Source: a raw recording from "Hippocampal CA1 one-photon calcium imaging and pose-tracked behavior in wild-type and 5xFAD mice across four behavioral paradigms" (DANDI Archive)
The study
A collection of miniscope recordings from dorsal hippocampal CA1 of freely moving mice in open fields and a contextual fear task, made to ask how CA1 cells represent place, movement, objects and context across days, genotypes and treatments.

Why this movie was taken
It is one memory-test session of many. A male 5xFAD (Alzheimer's model) mouse, 11 months old, is back in a chamber it explored two weeks earlier; one week earlier it got a footshock there, then the NMDA-receptor blocker MK-801 (0.3 mg/kg). No shock or injection today. Neurons express GCaMP6s (brighter when calcium rises), imaged through a GRIN lens. Left: fluorescence, fixed contrast. Right: local rise above each pixel's 30th percentile in the clip, diffuse background removed, black 0 to white +45.8%; field-wide changes show only on the left. Pixels 2.5 µm. The clip is 59.43 s, starting 209 s into the session; 178 frames, each averaging 10 raw frames (about 0.34 s), so faster changes are blurred. Rigid motion correction only; bleaching uncorrected. The animal is not shown; freezing was scored from separate video in repeated bouts from 9.5 s, the longest at 20.4-27.2 and 40.4-47.1 s. The clip was not chosen for its content.

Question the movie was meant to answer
Which parts of the CA1 field show calcium changes during re-exposure to the chamber, when, and do they bear any relation to movement or freezing?

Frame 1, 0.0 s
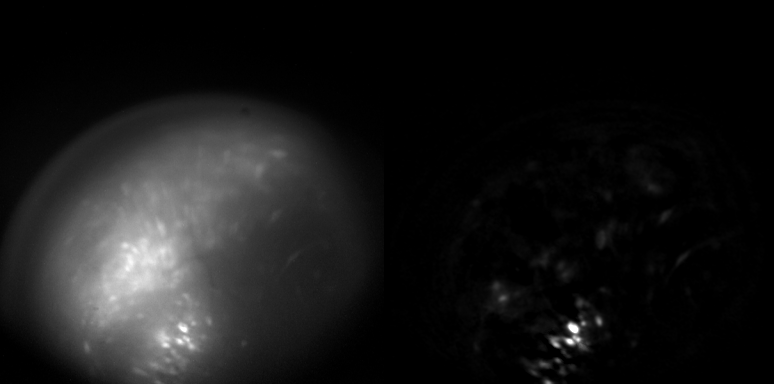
The system is the pyramidal layer of dorsal CA1, where excitatory neurons combine input from CA3 and entorhinal cortex under the control of local inhibitory cells. In other work, small, changing subsets of these neurons fire for particular places and contexts, and re-exposure can reactivate part of an earlier ensemble. Spike bursts open voltage-gated calcium channels, and GCaMP6s reports the calcium entry, decaying over a second or more, so a bright cell may have fired slightly earlier. This 5xFAD mouse carries amyloid pathology, which can disturb CA1 excitability. The session tests how CA1 behaves in the once-shocked chamber; MK-801 was given after the shock, so it may have affected consolidation, but this clip alone cannot show that.

At the start, before the first scored freezing bout, activity is sparse and local. A cluster of soma-sized spots near one edge stands well above its own baseline, one cell most strongly, with a few fainter cells beside it. The brightest broad area of tissue shows little local rise, so its glow is probably resting indicator and out-of-focus neuropil. The dim half is nearly silent, perhaps through poor expression or focus. The clustering may therefore partly reflect where cells are resolvable, and one frame cannot separate firing from slight tissue shift.

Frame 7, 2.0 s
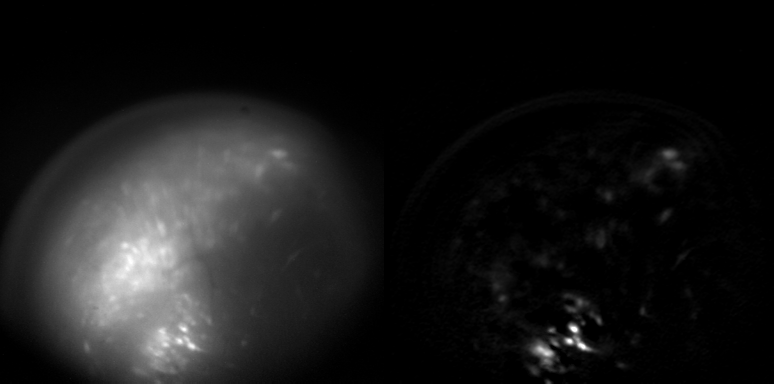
New CA1 cells join the active set while the first ones wane, so activity is passing between cells rather than rising everywhere. For about the first second the starting cluster holds its pattern and its strongest cell dims only slowly, as expected if GCaMP6s is reporting the tail of earlier firing. From 1.3 s a separate group near the opposite edge of the field brightens. By 1.7 s a cell beside the original pair lights up with a tapering extension, possibly a process, and by 2.0 s a broad patch next to the cluster has risen steeply. That patch is larger and softer than a soma, so it is probably several cells or neuropil below focus.

Neighbours changing in opposite directions favours firing over tissue shift, although the field's rim also shows faintly at 2.0 s, so slight movement may contribute. Distant groups rising within a second could share input, or coincide by chance. No freezing is scored yet.

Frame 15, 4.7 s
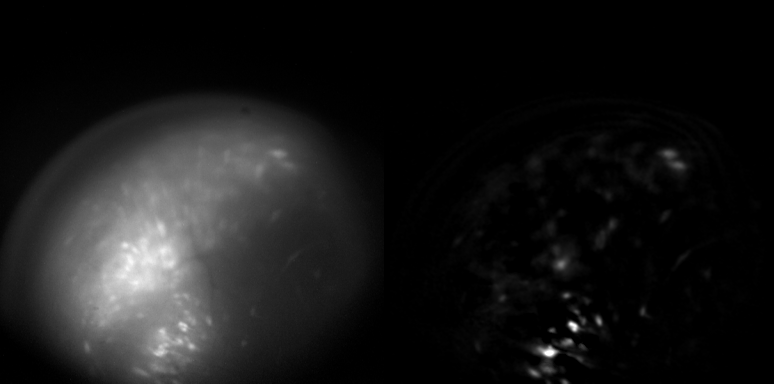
The active set keeps turning over within the same CA1 cluster, and one new site joins from the brightly glowing tissue. The broad patch sharpens into an intense, compact core that peaks at 3.0 s, while its soft surround fades. This refines the earlier reading: at least one soma near focus probably drives it, with scattered light or neighbours adding the halo. The core still looks intense at 4.7 s only because the local-rise display is at its ceiling; its raw fluorescence has already lost about a third of its rise. That slow fall fits calcium clearing after one strong burst, perhaps with weaker later spikes, as the cell with the tapering extension fades alongside it.

Two cells on the cluster's far side stand out from 3.4 s, and the strongest of the original cells pauses in its decline at 4.4 s. A blurred spot in the bright tissue grows gradually from 3.0 to 4.4 s, probably a deeper cell, so that region is not simply silent. Faint linear structures and the rim reappear at 4.4-4.7 s, so slight tissue shift may shape the latest changes. All this precedes scored freezing.

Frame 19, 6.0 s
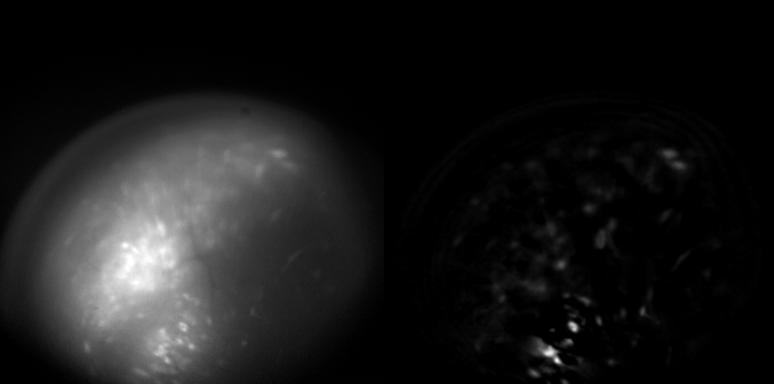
The whole field becomes diffusely brighter while the cluster's strongest cell keeps clearing its calcium, and then the cluster changes partners. From 5.0 s a diffuse band rises on the bright tissue's side nearest the cluster, and by 6.0 s overall glow has increased about 6% in the bright tissue and 4% in the dim half. Such a soft rise may reflect neuropil and many out-of-focus cells receiving or producing more activity together. Because the nearly silent half brightens too, haemodynamics, focus change or scattered light are equally likely. The animal is moving strongly here. The blurred spot in the bright tissue meanwhile fades, so its source is not following the general rise.

In the cluster, the compact core continues the decline that began at 3.0 s and has lost about half its rise by 6.0 s. At 6.0 s the soft surround returns on one side and a neighbouring cell brightens on the other, suggesting fresh firing by adjacent cells. The two far-side cells decline unequally, the outer one almost to baseline. No freezing is scored yet, so the rise accompanies movement, which does not show what causes it.

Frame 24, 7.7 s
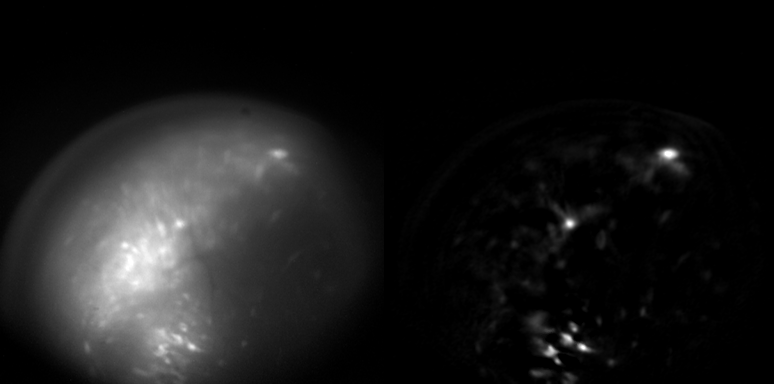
Several CA1 cells start firing almost together across distant parts of the field. At 6.4 s a cell with a tapering extension lights up in the cluster, peaks near 6.7 s and then declines slowly. It is probably the cell that fired at 1.7 s, which would make this a second burst, with calcium entering fast and clearing slowly.

By 7.4 s three sites rise within one averaged frame: that cell's neighbour, a cell at the opposite edge, and a previously quiet cell in the bright tissue, the last two much stronger by 7.7 s. The bright-tissue cell shows faint arms radiating from its core, probably calcium-filled dendrites, though its type cannot be told. Shared input could align these onsets, but so could chance.

The faint patches across the bright tissue fade meanwhile, and so do the line-like structures, so slight focus shift may have contributed to that earlier rise. The new compact signals are better explained by firing. They fall in the clip's two seconds of strongest body movement, with freezing scored about two seconds later, but one coincidence cannot show that movement drives them.

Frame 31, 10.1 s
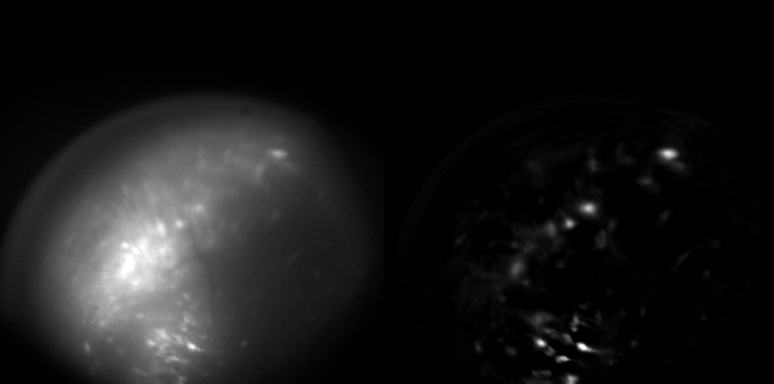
CA1 passes from the decay of one set of bursts to a new round of firing, while the field's diffuse glow begins to fall as scored freezing starts. After 8.1 s the bright-tissue cell dims steadily and its radiating arms fade with it, which supports their being its own dendrites. The opposite-edge cell declines more slowly, perhaps because it keeps firing. Most cluster cells also fade until 9.4 s, but a site at the field's edge rises at 8.1 s and a blurred source, probably a deeper cell, appears in the bright tissue at 8.4 s and persists.

At 9.7 s a cell next to the dimming bright-tissue cell rises sharply from a faint trace at 9.4 s, together with a cluster cell. A cluster cell with a tapering extension rebounds at 10.1 s, suggesting fresh bursts.

These onsets fall around the freezing start at 9.5 s, but turnover was similar beforehand. The diffuse glow behaves differently, dropping from 9.4 to 10.1 s by about 3% in the bright tissue and 9% in the dim half. Less neuropil activity, blood-volume change or a focus shift as the animal stops could each do this.

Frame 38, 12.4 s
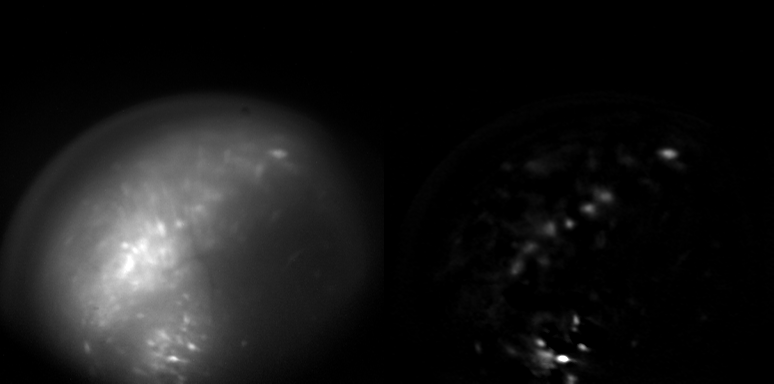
Firing shifts from one CA1 cell to its neighbour within the cluster, while most of the round that began near 9.7 s decays. The cell with the tapering extension dims steadily from 10.4 s, but an adjacent cell brightens over about a second and stays the strongest source through 12.4 s. Its raw fluorescence takes a second step up at 12.1 s, so it fires at least two bursts. At 12.1-12.4 s a small cell on the cluster's far side brightens, and a soft patch rises beside the dominant cell, probably from neurons or neuropil below focus.

In the bright tissue, the cell that rose at 9.7 s fades slowly, while blurred, probably deeper, sources join at 10.4 s and again at 12.1-12.4 s. The opposite-edge cell also declines gradually.

Freezing bouts have begun, and resolved CA1 cells show neither a common silence nor a synchronized surge. The diffuse glow does keep falling, about 5% below its pre-freezing level in the bright tissue and 11% in the dim half by 12.1 s, as movement subsides. Cells rising while neighbours fall argues against tissue shift as the main cause of the cellular signals.

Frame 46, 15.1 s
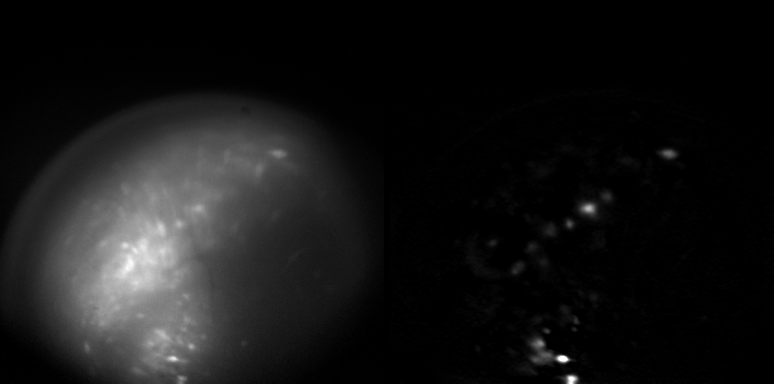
CA1 firing narrows onto a few strongly active cells while most other sources decay. The cluster's dominant cell looks constant at the display ceiling, but its raw fluorescence sags to 13.8 s and rises again at 14.4-14.8 s, so it fires another separate burst. The site at the field's edge, active earlier at 8.1 s, declines until 13.1 s, then climbs from 13.4 s to an intense signal by 14.1 s and stays bright.

In the bright tissue, one of the blurred sources jumps at 13.8 s, peaks near 14.1 s and then declines slowly, while the others in its chain dim. This marks it as a separate, probably deeper cell rather than part of a regional rise. At 14.1 s the soft patch beside the dominant cell also strengthens on its outer side, as the small far-side cells fade.

A faint arc in the bright tissue from 13.8 s looks less like a cell; it appears as the tissue sits about a micrometre off its usual position, so focus shift or a vessel edge is likely. These onsets fall just around a freezing bout that starts at 13.5 s. Diffuse glow meanwhile falls a further 6% in both halves of the field, so cells can fire strongly while the background dims.

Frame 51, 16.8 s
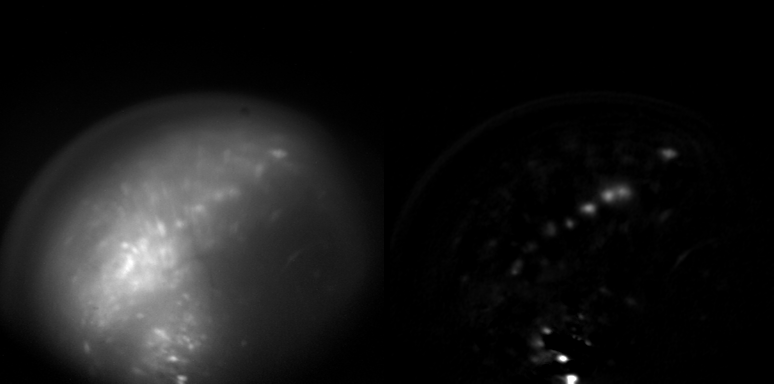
Two neighbouring sources in the bright tissue switch on together, extending the chain of active cells there, just after a freezing bout ends at 15.6 s. Both rise within one averaged frame at 16.1 s, one from a faint trace and the other from near baseline, and both remain bright through 16.8 s. They are blurred and partly merged, so they are probably two deeper cells sharing input, though overlapping glow from one cell could make the pair look more synchronous than it is. The chain's earlier leader fades gradually meanwhile, as expected if its calcium is clearing.

In the cluster, the edge site takes a fresh step up at 15.8-16.1 s, indicating another burst, while the long-dominant cell begins to dim and the soft patch beside it fades. A small cell nearby strengthens modestly.

Diffuse glow rises at the same time, by about 4% in the bright tissue and 13% in the dim half, and the tissue shifts nearly 2 µm at 16.1 s before settling, both fitting renewed movement. The pair and edge site stay bright after the shift ends, which favours firing. The faint arc fades as the tissue settles. Tiny far-side spots start to sharpen at 16.8 s, too weakly to tell firing from refocusing.

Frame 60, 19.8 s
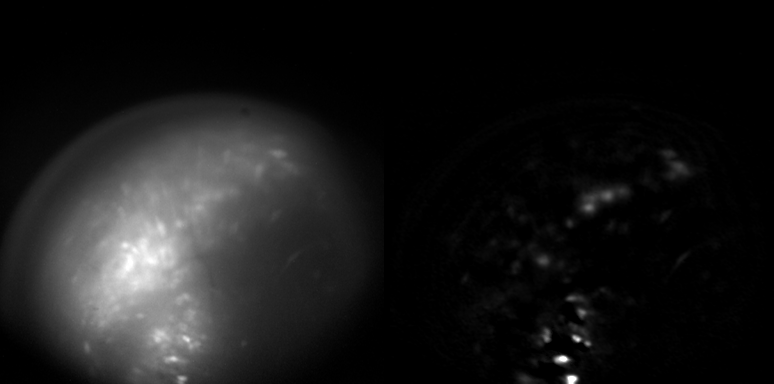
CA1 recruits a fresh set of cells across the field during renewed movement, just before the long freezing bout at 20.4 s. In the cluster, the small cell that had strengthened modestly brightens from 17.1 s, and fine processes fan out from it at 17.8-18.5 s, then fade. These are probably its dendrites filling with calcium during a strong burst and clearing sooner than the soma. A tailed cell on the cluster's bright-tissue side switches on at 17.8 s, strengthens by 18.8 s, then declines, and at 19.8 s two more cells rise nearby. One lies among the far-side spots and had already fired a weaker burst at 17.1 s.

New sources also join the opposite-edge cell at 18.5 s and the bright-tissue chain by 18.8 s, and a blurred, probably deeper cell follows at 19.5 s. The edge site and the dominant cell both rebound, at 19.5 and 18.1 s, showing renewed bursts. These onsets are staggered over two seconds, so they look like continued turnover rather than one signal announcing freezing.

Diffuse glow rises about 8% in both halves of the field from 18.8 to 19.8 s, again alongside movement and in tissue with few resolvable cells, so it need not come from these neurons.

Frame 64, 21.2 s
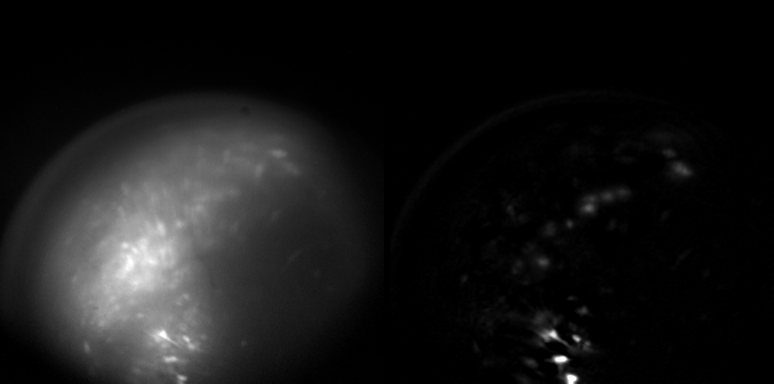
One cluster cell fires a strong burst that fills its processes with calcium, about 0.8 s into the long freezing bout. Next to the pair of cells on the cluster's bright-tissue side, a soft glow rises at 20.5 s. Within one averaged frame at 21.2 s, a bright, roughly triangular soma appears with a thick process toward the far-side cells and finer processes fanning the opposite way. This resembles a pyramidal neuron lying obliquely, with apical and basal dendrites, though its type is unproven. Back-propagating spikes or a dendritic plateau could open calcium channels throughout the arbor. The rim also strengthens slightly, but tissue shift would not produce so intense and local a signal.

A far-side cell peaks at 20.1 s and then dims, as do cells farther up the cluster, while the dominant cell and edge site stay intense. A faint, probably deeper source joins the bright tissue at 20.5 s. Freezing onset therefore brings no common surge or silence among resolved cells. The diffuse glow does fall, by about 4% in the bright tissue and 7% in the dim half between 20.5 and 21.2 s, as it did when freezing first began. One cell's burst against that falling background cannot establish a link.

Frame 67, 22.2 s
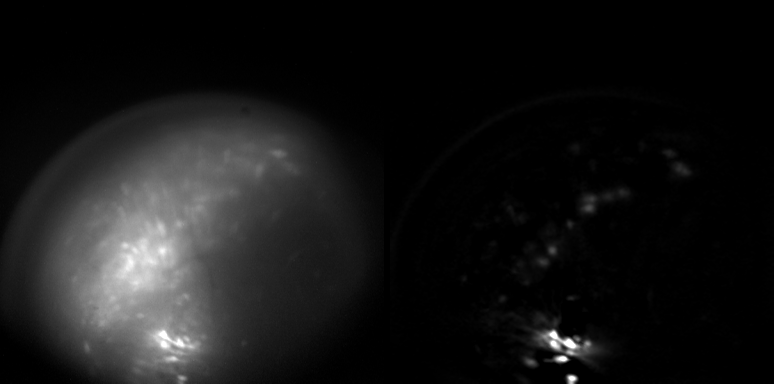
A tight group of neighbouring CA1 cells is recruited one after another, turning one cell's burst into a local cascade. The triangular soma strengthens at 21.5 s as the far end of its thick process swells. By 21.8 s that end is a soma-sized source as bright as the first, and by 22.2 s a third soma beside them joins it, with smaller neighbours rising. Spikes cross a dendrite in milliseconds, so this stepwise spread over about a second fits separate cells better than calcium travelling along one; the thick process I called a probable apical dendrite may partly belong to the second cell. Fine processes fan out more widely, probably dendrites of several cells.

Shared CA3 input, or weak local inhibition, which amyloid can promote, could recruit neighbours like this, but neither is tested here. A cell in the bright-tissue chain also switches on at 21.5 s and holds, while the edge site begins to dim and an upper cluster cell fades. All this occurs within the long freezing bout, yet stays local, and one coincidence does not link it to freezing.

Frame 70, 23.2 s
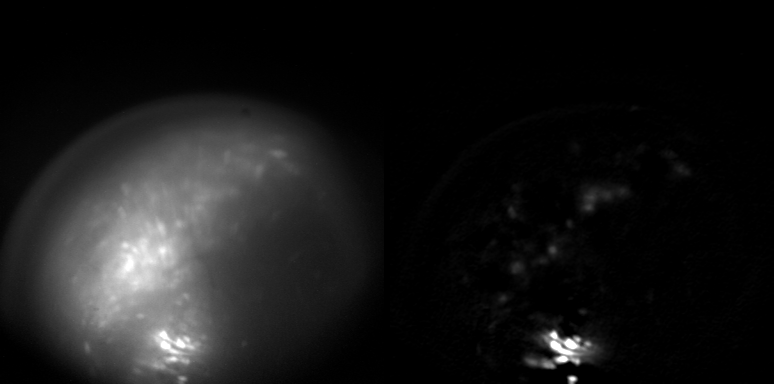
The local cascade keeps recruiting neighbours while its first burst begins to clear from the fine processes. The third soma strengthens at 22.5 s and stays bright, and by 23.2 s an elongated source beside it has risen enough to join it in one continuous band. A cell or thick dendrite could fill that gap, and saturated, scattered light makes the two hard to separate. Two elongated sources on the edge-site side of the group also brighten from 22.5 to 22.8 s, and a small neighbour strengthens by 23.2 s.

The fan on the bright-tissue side fades from 22.8 s while the somata stay intense, probably because thin dendrites clear calcium faster than cell bodies, or because later spikes invade them less. The streaks on the dim-half side, which began later, are still near their strongest at 23.2 s, so the two fans probably belong mainly to different cells.

In the bright tissue, two blurred, probably deeper sources appear at 22.8 s as older chain cells dim, so turnover there continues on its own schedule. The animal is still in the long freezing bout, yet strong activity remains confined to this cluster; diffuse glow rises only about 5%, partly alongside a slight tissue shift at 23.2 s.

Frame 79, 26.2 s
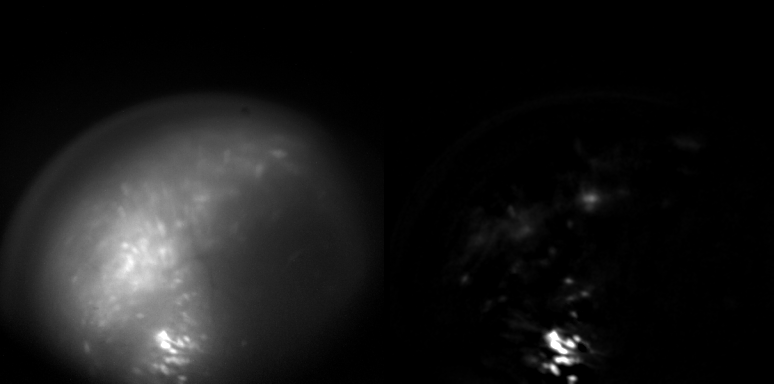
The local cascade reaches its peak near 23.8 s, then stops spreading through its original group, and new firing moves to small cells on the side facing the bright tissue. At 23.5 s the small far-side neighbour fires strongly, at 23.8 s an elongated source near the edge-site side flares, and by 24.2 s a compact cell next to it follows and persists. The dim-half streaks fade after this and are gone by about 25 s while several somata stay intense, and gaps between them become clearer. This supports separate neighbours with sustained or repeated firing, although saturation hides individual bursts.

Beyond the cluster, a cell with a short tail switches on at 23.8-24.2 s and decays while another farther out rises at 25.2 s and peaks near 25.5 s. Staggered input could produce this order; it does not show one cell driving the next.

Older, blurred bright-tissue sources mostly dim. At 25.9 s one chain cell rebounds with short radiating arms and a diffuse band appears, perhaps neuropil or a focus shift; by 26.2 s the triangular soma's neighbourhood brightens again. The long freezing bout continues, so freezing coincides with ongoing turnover rather than one fixed active set.

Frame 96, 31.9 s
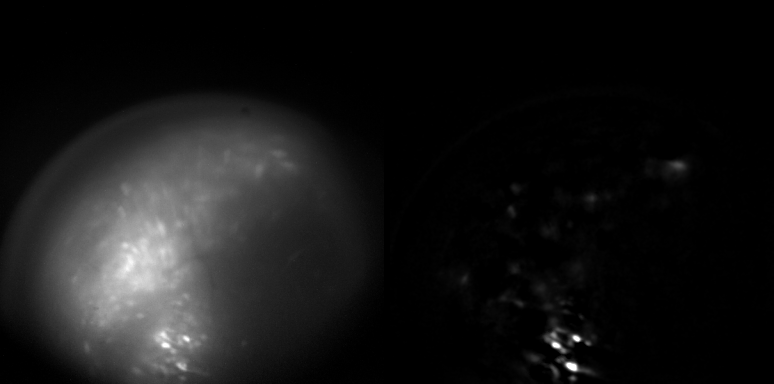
The local cascade winds down as its neighbours fall out of step, then a different cell beside the edge site fires strongly. From 27.2 to 29.9 s the triangular soma and most of its partners dim gradually and separate into distinct spots, as expected when bursting stops and calcium clears. The small compact cell next to them fires again at 27.5 s instead, and one original soma dims, then rebounds at 30.6 s, so these neighbours no longer share one time course.

The new cell appears at 30.2 s and by 30.9 s shines intensely with a long tapering process. By 31.9 s the process has fallen to about half its own peak while the soma keeps nearly 90%, suggesting a burst that invaded a dendrite, which cleared first. The opposite-edge region also brightens at 31.9 s, as the chain cell with radiating arms decays slowly.

The diffuse band shrinks to a faint arc and then vanishes, more like focus shift than firing. The wind-down spans the end of the long freezing bout at 27.2 s but continues through further bouts from 27.8 and 30.0 s, so the animal is immobile for most of it. Both the decline and the fresh firing happen during freezing, which ties neither to it.

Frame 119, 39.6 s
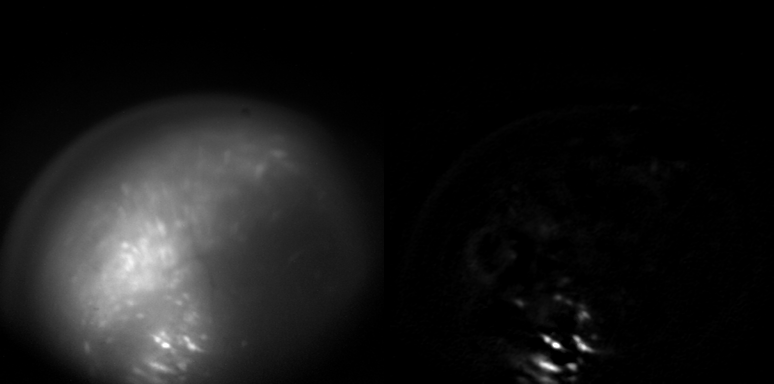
CA1 activity contracts back into the cluster, where cells fire again at different times while the rest of the field quiets. One original soma dims by 34.6 s, rebounds strongly by 35.6 s, and is matched by its neighbour at 38.3 s, when fine processes fan out toward the bright tissue. By 39.6 s those processes have faded but both somata stay bright, again consistent with thin dendrites clearing calcium first. On the dim-half side, the cell with a tapering extension bursts at 33.6, 36.3 and 39.6 s. Its neighbour is fading at the first burst but brightens with it at the other two, so this pair does not alternate strictly.

Beside the edge site, the tailed cell stays bright until about 35.3 s, then wanes, while an elongated neighbour rises at 34.6 s and surges from 36.3 to 36.9 s. That handover may reflect changing input or local inhibition, though neither is measured.

The opposite-edge cell and bright-tissue chain decay to near baseline, leaving a faint ring that probably reflects focus shift. The animal freezes for most of this interval, so the elongated cell's surge occurs within a bout (35.8-39.0 s) while the chain falls quiet. Immobility therefore does not set one level of activity for the field.

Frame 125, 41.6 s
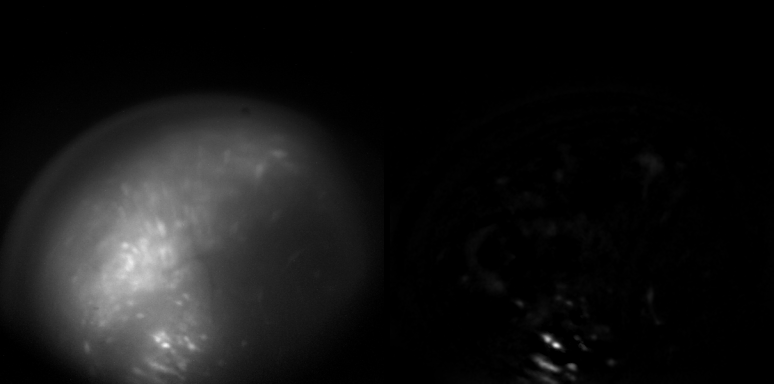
The cluster's firing subsides across the start of the long freezing bout at 40.4 s, as several neighbours stop bursting at about the same time and their calcium clears. The pair on the dim-half side, which had just fired at 39.6 s, fades steadily from 40.0 s and is nearly at baseline by 41.6 s, and the small far-side cells fade with it. The elongated cell beside the edge site also dims, but stays visible. The other pair declines least, and its weaker soma rises again at 41.0-41.3 s, so that cell is probably still firing.

Such smooth decay over one to two seconds fits GCaMP6s following the end of bursts. Because the fading began before scored freezing and calcium lags spiking, firing probably fell before the bout; freezing did not visibly trigger it. The earlier long bout coincided with a spreading cascade instead, so the two bouts share no common cellular pattern.

The diffuse glow is more consistent. It stays high through the brief gap in freezing, then falls from 40.6 to 41.6 s by about 8% in the bright tissue and 10% in the dim half, as at earlier onsets. One small cell toward the dim half brightens at 41.0 s, so recruitment continues. A diffuse patch near the opposite edge and faint line-like structures may reflect slight tissue shift.

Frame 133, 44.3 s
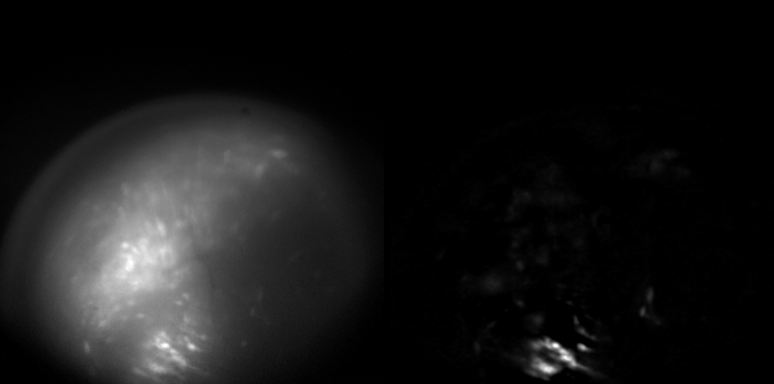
The cluster fires again in the middle of the long freezing bout, so the quieting around its onset was brief. A third soma lines up with the surviving pair at 42.0 s, while the far-side cell with a tapering extension, which last burst at 39.6 s, fires again at 42.0 s, peaks at 42.3 s and then declines. The pair's outer soma fades meanwhile, so these neighbours do not rise and fall together.

At 43.0 s a broad patch rises on the pair's bright-tissue side, and by 44.0 s an intense source appears at or next to the elongated cell by the edge site. By 44.3 s these signals merge into a ring-like group with a tapering process toward the dim half, probably a dendrite filled by a strong burst. The stepwise spread resembles the cascade at 21-23 s, so this patch of CA1 may be recruited repeatedly by shared input or weak local inhibition, neither measured here.

The rim and faint bright-tissue patches at 43.0-43.3 s suggest slight tissue shift, which could also explain the linear structure in the dim half. The cluster's rise is too large and local for that, but one renewed burst does not tie it to freezing.

